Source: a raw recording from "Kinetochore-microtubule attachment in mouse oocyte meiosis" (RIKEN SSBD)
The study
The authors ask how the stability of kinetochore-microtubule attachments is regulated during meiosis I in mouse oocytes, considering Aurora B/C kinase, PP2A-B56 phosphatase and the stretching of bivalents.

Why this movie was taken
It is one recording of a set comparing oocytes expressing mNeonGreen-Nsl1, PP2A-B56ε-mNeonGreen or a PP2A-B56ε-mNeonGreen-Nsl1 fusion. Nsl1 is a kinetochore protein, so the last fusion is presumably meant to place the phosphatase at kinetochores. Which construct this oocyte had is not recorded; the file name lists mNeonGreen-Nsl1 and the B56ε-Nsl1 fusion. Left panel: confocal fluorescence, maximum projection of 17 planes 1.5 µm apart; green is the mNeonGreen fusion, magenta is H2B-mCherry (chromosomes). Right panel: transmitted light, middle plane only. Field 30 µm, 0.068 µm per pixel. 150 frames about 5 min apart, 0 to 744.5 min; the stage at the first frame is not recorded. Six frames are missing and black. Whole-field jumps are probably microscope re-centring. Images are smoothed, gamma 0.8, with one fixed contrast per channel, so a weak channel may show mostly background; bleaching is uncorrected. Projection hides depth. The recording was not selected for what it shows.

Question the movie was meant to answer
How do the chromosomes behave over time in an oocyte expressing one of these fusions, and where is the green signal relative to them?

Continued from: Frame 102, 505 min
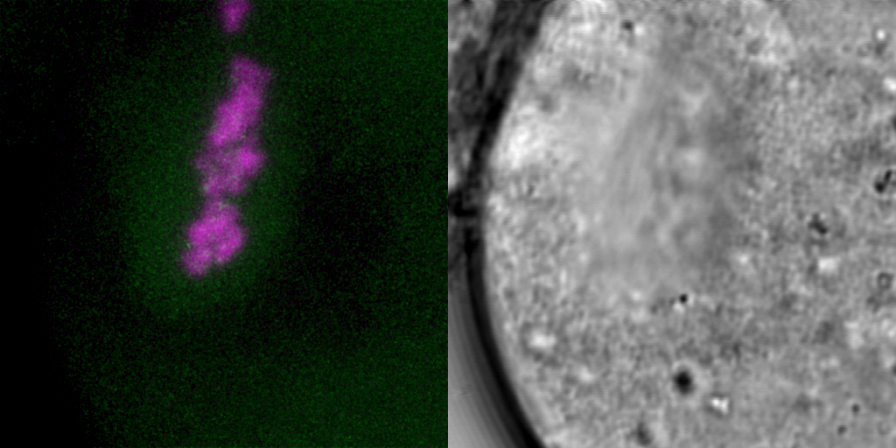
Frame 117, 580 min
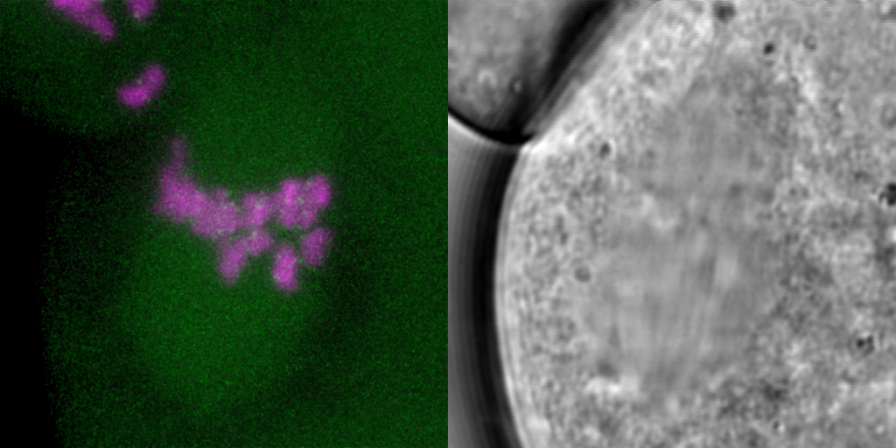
The egg is in prometaphase II, gathering its dyads onto a second spindle. At 520 to 530 min they are scattered over about 16 µm. Outliers on one side rejoin by 540 min, one on the opposite side by 570 min, and another closes in last, leaving an uneven band about 8 to 10 µm deep at 580 min. Microtubule-driven congression probably explains this, but the jagged band is not yet a finished metaphase II plate.

Transmitted light shows fine fibres running across the band on both sides from 555 min, probably microtubules, within an organelle-poor zone lying roughly parallel to the nearby cell margin. Diffuse fusion signal fills the same zone, supporting spindle enrichment or organelle exclusion. Fusion specks dot the dyads at 580 min, suggesting kinetochores, though sister pairs are unresolved.

A neighbouring cell, separated by a sharp cleft and containing separate H2B-marked bodies, comes into view by 580 min. It is very probably the first polar body, confirming that cytokinesis succeeded.

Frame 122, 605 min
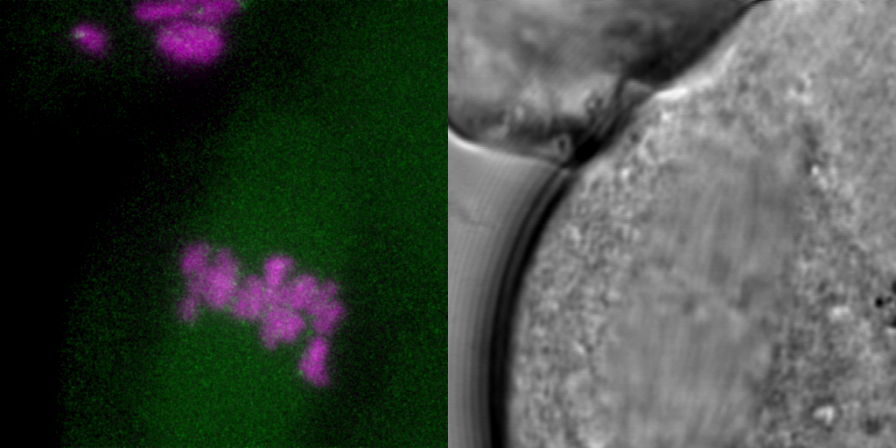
The egg is tightening its dyads toward a metaphase II plate. The dyad jutting from the band's margin-facing end draws in by 590 min, and the gap between the main row and the dyads beside it closes between 600 and 605 min, leaving most of the H2B-marked band about 5 to 6 µm deep. Continued microtubule-driven congression probably explains this. One dyad still angles off the opposite end, so alignment is nearly but not fully complete.

Transmitted light at 605 min shows clearer fibres on both sides, roughly perpendicular to the band, as expected of a bipolar spindle. The diffuse fusion signal again fills both halves of this zone; specks on the dyads are too faint to show how sister kinetochores are attached.

The spindle stays roughly parallel to the egg margin, while the polar body's edge of contact shifts about 5 µm along it relative to the plate. The polar body's border becomes folded and its H2B-marked bodies change arrangement from frame to frame, probably because it is rotating or deforming.

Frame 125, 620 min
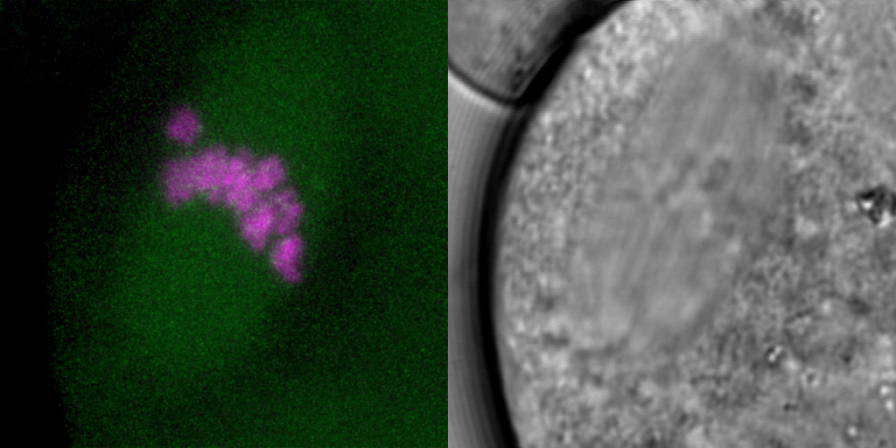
The egg remains in late prometaphase II: its near-plate loses order as one dyad backs out. At the margin-facing end, this dyad stands out as a corner knob at 615 min and is separated by a gap at 620 min, about 3 to 4 µm from the band toward the pole nearer the polar body. Earlier tightening was therefore not stable. Loss or correction of a kinetochore-microtubule attachment could explain the step; tilting of the disc in projection could exaggerate it. The dyads at the opposite end now trail toward the other pole, bending the H2B-marked band into an arc, so congression is incomplete at both ends.

The spindle is nearly all in view at 620 min, a bipolar barrel about 20 µm long with fibres in both halves, roughly parallel to the egg margin. Diffuse fusion signal fills the same zone; specks on dyads still do not resolve sister kinetochores.

The polar body's folded border is smooth again by 610 min, so its deformation was transient.

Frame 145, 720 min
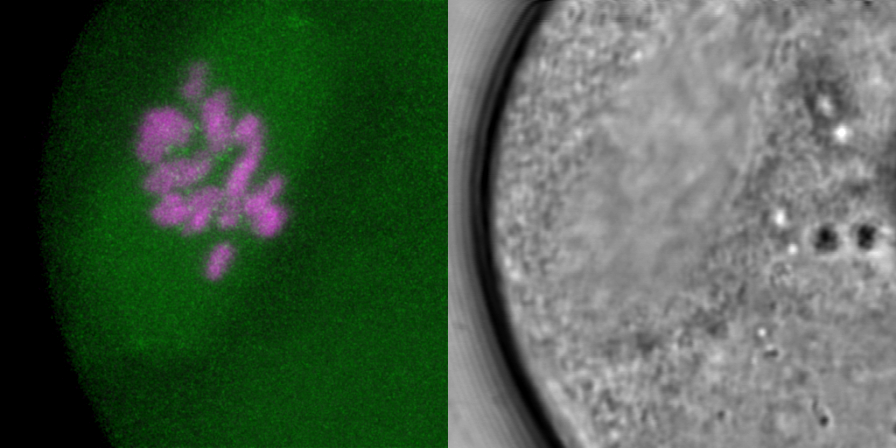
The egg briefly completes its row, then its dyads open into a hollow, ring-like array, so metaphase II alignment is not sustained in this view. The displaced dyad touches the band again at 625 min and the arc straightens by 635 min, making the retreat at 620 min temporary. By 650 min the H2B-marked band has broadened along the spindle axis, from about 7.5 to 10.5 µm deep; it tightens slightly to about 9 µm by 675 min, then opens again, with a gap between two rows from about 690 min and a depth of nearly 14 µm, outliers included, at 720 min. Dyads bridge the ends of the rows, which do not keep parting, and this argues against anaphase II.

A disc tipping toward face-on view would open this way, and the parallel spindle fibres do blur into wavy texture by 720 min. The array's extent across the axis stays near 11 to 12 µm, as tipping predicts. However, the zone of diffuse fusion keeps its direction and its length of about 26 µm, so the spindle can have tipped only modestly. Some loss of alignment along the axis is therefore probably real, and attachments or spindle order may be loosening. One dyad stands off toward the pole farther from the polar body by 700 min, another opposite it by 720 min.

Fusion specks edge some dyads near the gap, but sister kinetochores remain unresolved.

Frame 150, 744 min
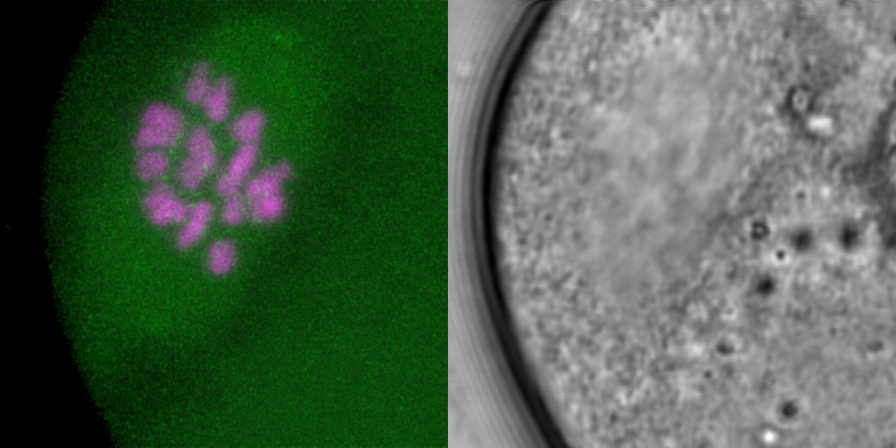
The egg remains in meiosis II, its dyads rearranging into an evenly spaced, disc-like array without separating into two sets. Most of the change comes between 720 and 735 min: the two-row, hollow pattern is lost as a dyad group that lay across the gap turns and shifts into the centre, and neighbouring dyads become distinct. The H2B-marked array stays about 11 by 13.5 µm, so it is not spreading further. The dyad toward the pole farther from the polar body remains set off, while its opposite now lies beside a neighbour.

Two readings remain. Parallel fibres have given way to mottled texture in the single transmitted-light plane, which fits a plate tipped somewhat toward the viewer. The diffuse fusion zone, however, still has the direction and length of about 26 µm that it had when the row was edge-on, so the tip is probably small. A modest tilt could widen the plate by a few micrometres, and the rest is more likely real scatter of dyads along the spindle.

Anaphase II has not begun, consistent with metaphase II arrest in unfertilised eggs. Sparse fusion specks still do not resolve sister kinetochores.

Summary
A prophase I oocyte releases its chromosomes into the cytoplasm and builds a spindle that sorts homologues, then holds sister chromatids together on a second spindle. The nucleolus disappears by 35 min as the nucleus breaks down, and H2B-marked chromatin condenses into bivalents. From 75 min these spread around a presumed microtubule ball. The organelle-poor zone, filled with diffuse fusion, is round at 115 min and about 28 by 18 µm by 190 to 205 min, so the ball probably becomes a bipolar spindle then. Kinetochore puncta come to mark both ends of bivalents: on about half by 230 min, on most and nearly parallel by 265 min, and on up to 18 of 20 by 300 min. Bi-orientation therefore precedes alignment, since the bivalents are still scattered along the spindle at 265 min. They congress by 310 min and tighten by 375 min, as the spindle turns nearly end-on and back. Homologues split almost together by 405 min, about 6 h after nuclear breakdown, as expected from separase activation. The retained dyads cluster by 445 min, reopen from 485 min without a visible nucleus, and join a second spindle by 580 min, beside a probable polar body. They remain unseparated at 744 min, consistent with metaphase II arrest.

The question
The movie answers this largely. Chromosome behaviour is clear: repositioning (120 to 265 min), gradual bi-orientation (about 205 to 300 min), alignment (270 to 375 min), nearly synchronous homologue separation (405 to 415 min) and meiosis II without sister separation. About 40 bodies at 410 min fit full separation of 20 homologue pairs, but an equal division is unproven. The fusion first marks centromere-like clusters, coats chromatin at 25 min and leaves by 50 min. Puncta then build up at bivalent tips from about 95 min, outnumber background many times by 205 min, sit at opposite ends of bivalents before anaphase and lead both sets of dyads poleward, so kinetochore localisation is well supported. The construct is unknown, and no oocyte of known construct is available for comparison, so effects of tethered PP2A-B56 on attachment stability cannot be judged.

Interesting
First, the fusion floods chromatin at 15 to 25 min and leaves by 50 min. This could be a brief nuclear import and binding step ended by Cdk1 phosphorylation. I am confident of the pulse but not its cause. Free mNeonGreen, a nuclear-envelope leak reporter and timed Cdk1 inhibition would test it.

Second, diffuse fusion marks the presumed spindle zone from early prometaphase I (about 55 to 115 min), follows it through anaphase I and fills the second spindle. It could bind spindle components or simply fill organelle-free cytoplasm. Its excess over the surroundings stays roughly constant to about 310 min while the surrounding signal falls more than tenfold, which fits simple exclusion poorly, although fading autofluorescence could mimic this. Comparing free mNeonGreen with labelled tubulin, plus FRAP and brief microtubule depolymerisation, would help.

Third, the meiosis II plate looks unsettled: one dyad retreats and returns (615 to 625 min), and the row opens by 650 min and again from 690 min. The retreat is fairly certain. Tilt probably contributes to the opening, but the fusion zone keeps its length of about 26 µm, so some scatter along the spindle is probably real. Attachment correction or light damage are possible causes. Labelled spindle poles with full three-dimensional tracking, cold-stable microtubule staining, construct controls and reduced light exposure would separate these.

